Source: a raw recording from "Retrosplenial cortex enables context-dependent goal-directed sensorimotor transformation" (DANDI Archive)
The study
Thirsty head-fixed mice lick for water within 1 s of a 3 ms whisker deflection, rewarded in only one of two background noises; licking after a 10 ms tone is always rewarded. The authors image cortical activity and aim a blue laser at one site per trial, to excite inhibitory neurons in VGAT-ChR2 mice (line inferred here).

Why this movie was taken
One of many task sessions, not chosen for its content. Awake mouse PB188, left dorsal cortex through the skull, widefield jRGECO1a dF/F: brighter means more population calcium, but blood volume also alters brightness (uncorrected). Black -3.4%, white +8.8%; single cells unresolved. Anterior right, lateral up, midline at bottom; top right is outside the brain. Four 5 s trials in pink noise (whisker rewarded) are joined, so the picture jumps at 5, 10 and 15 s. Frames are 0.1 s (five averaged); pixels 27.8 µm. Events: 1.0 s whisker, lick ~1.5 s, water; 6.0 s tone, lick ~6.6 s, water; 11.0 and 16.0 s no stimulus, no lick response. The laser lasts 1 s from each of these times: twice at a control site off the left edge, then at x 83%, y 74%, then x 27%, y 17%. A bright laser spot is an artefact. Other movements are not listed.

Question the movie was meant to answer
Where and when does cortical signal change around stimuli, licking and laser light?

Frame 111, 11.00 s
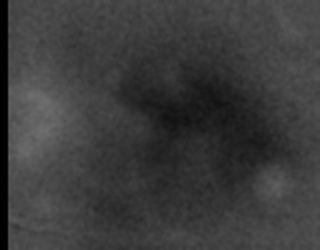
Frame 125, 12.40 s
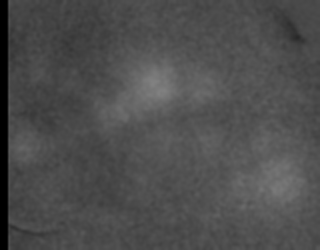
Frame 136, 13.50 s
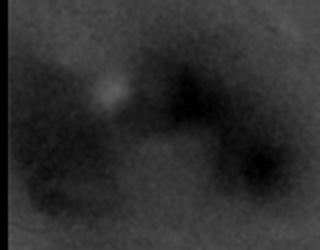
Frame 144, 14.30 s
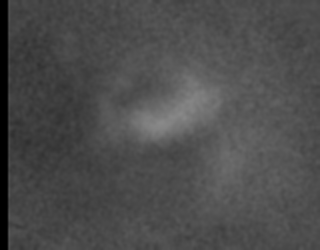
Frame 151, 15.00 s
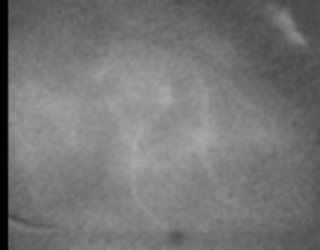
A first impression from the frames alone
Laser pulses at opposite ends of the hemisphere are accompanied by troughs overlapping in the same sensorimotor core. Seen: the third pulse is frontomedial and the fourth posterolateral. Neither trough looks like a disc centred on its visible laser spot. At 11.90 s and 17.00 s the deepest signal, at the display floor, overlaps in face, barrel and forelimb cortex, and most of it is gone about 0.2 s after each laser end. Known: driving GABAergic neurons silences nearby cortex and can remove drive to connected areas. Inference: a shared recurrent sensorimotor core may be unusually dependent on input from several areas. Alternatively, blue light may cause a site-independent change, by vision or arousal. The artefact hides tissue under the spot, the first trough began before light, and laser-free troughs occur here, so chance remains possible.

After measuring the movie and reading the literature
Distant silencing laser sites dim overlapping sensorimotor cortex
In all six no-stimulus trials with a silencing laser aimed at the brain (two mice, six spots), the calcium signal fell in overlapping central sensorimotor cortex, but that region also varies most without light, so it need not be specially dependent on input.

What speaks against the claim comes first. The pixels at the display floor in the two named frames share nothing, and areas below -2.5% share 42% and 29%. The first fall began about 0.2 s before light, and a similar laser-free dip followed. Only one of the two trials passes both sham tests. The movie has no matched control: its control-site pulses came with stimuli and licking.

What is seen: in a quiet mouse, light at frontomedial and then posterolateral cortex coincided with lower calcium signal in central sensorimotor cortex, -2.1% and -2.8%, with dip centres 3.2 and 2.6 mm from the spots. Across four sessions of two mice, the core dipped in 6 of 6 no-stimulus on-brain trials and 7 of 9 on-brain trials in all; 3 of 9 pass both shams. Pooled tests against no-lick control light give p=0.016-0.038 and, without stimuli, p=0.024 (6 vs 3). But all those controls come from one mouse, and within it the one-sided p is 0.056. A barrel-cortex disc shows no difference (p=0.55). Signal rose after laser end in 9 of 9 on-brain trials, but in 3 of 7 control trials too.

Why the same place? Raw troughs barely move with the laser (slope about 0.2 front to back, none medial to lateral), which suits a shared core. Yet dip depth follows laser-free variability in most maps, in control maps also. Scaled by it, troughs follow their sites better at a strict threshold (slope about 0.6, p about 0.014), less at a looser one (p 0.04-0.30). The bright artefact also hides tissue under each spot. Averaging and clipping cannot create such dips, but selecting single trials can make two look like a rule.

The best reading is inhibition that spreads by withdrawal of excitation and shows most where there is most signal to lose. Opsin line, spikes, route and movement are untested. The paper reports widespread decrease after wS1 inhibition, a narrower effect after wM1/2 inhibition, and none in opsin-negative mice. Spread with rebound and loss across the somatosensory network after silencing S1, M1 or S2 are known; wM1 input is not needed for whisking activity in wS1. New is only the central overlap of six single no-stimulus trials at six sites. State-matched averages per site would settle whether more is there.

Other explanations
(1) A core unusually dependent on many inputs, beyond gain: raw centroids hardly follow the site (x slope 0.2, y 0; SD 0.8 x 0.3 mm, sites 2.1 x 1.8 mm). Against: SD scaling, r 0.36 between the two trials in question, the barrel disc does not differ from control. About 8%. (2) Spontaneous down-swings: laser-free dips look similar, trial 3 began before light, 6 of 9 trials fail at least one sham, and the within-mouse no-lick test is p=0.056. Against: three strong trials at sites 27,17, 49,17 and 61,31, each light-locked at both ends, and the pooled tests. About 15% for the whole pattern; about 40% as a large part of trial 3. (3) Vision or arousal: posterior cortex brightens in trial 3 (+2.7) but falls in trial 4 (-2.8); the paper's caption states no widespread inhibition in opsin-negative mice. About 5%. (4) jRGECO1a photoconversion explains the bright spots and pushes the visible trough away from them; it cannot darken distant cortex. (5) Blood volume, uncorrected: recovery within 0.1-0.3 s seems too fast (inference). (6) Cessation of movement: untested, no video; licking trials have raised core signal, so behaviour confounds lick against no-lick comparisons.

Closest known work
Nearest: PMC13313688 (opened, passages): same data and method; widespread remote decrease by site in whisker trials; its wM1/2 result argues against one common core for evoked activity. Left as new: only that raw troughs of six no-stimulus trials at six sites overlap centrally, one trial each. PMC8795561 (opened, passages): VGAT-ChR2 silencing of S1FL, M1 or S2 lowers blood-volume signal across the ipsilateral somatosensory network, so overlapping remote loss at rest is known; differs in fMRI, anaesthesia, 20 s light, three sites. PMC6892606 (opened, passages): photoinhibition spreads 1 mm or more beyond light through coupling, with rebound; spikes, shorter distances than the 2-5 mm seen here. PMC10860602 (opened, passages): wM1 input is not needed for whisking activity in wS1, against generic frontal dependence of barrel cortex. PMC8457825 (opened, passages): heterogeneous remote effects, monkey V1. PMC8285666 (opened, passages): orofacial cortex is briefly suppressed after whisker stimuli without light.

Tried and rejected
Overlap of floor pixels: none. Barrel cortex as part of the shared core: an atlas wS1 disc does not separate on-brain from control (p=0.55), and an atlas tjS1 disc fails within PB187 (p=0.39). Disc choice: four central discs give no-stimulus p=0.024, while within-PB187 p is 0.056 in three and 0.19 in one. Consistent visual response to light: sign varies. Full site-independence: weakened after SD scaling, threshold-dependent. The first core disc was chosen after seeing the main movie. tdTomato movie not usable as a light control because timing is uncertain. The panel titled 'active 7' averages eight trials. Data processing: subtracting each pixel's own baseline cancels in the differences; clipping only makes troughs look shallower; 0.1 s averaging and 0.8 px smoothing cannot make mm-wide, 1 s dips. Choosing single trials from a session can make two dips look like a rule. Differential F0 could scale dF/F between areas and was not testable.

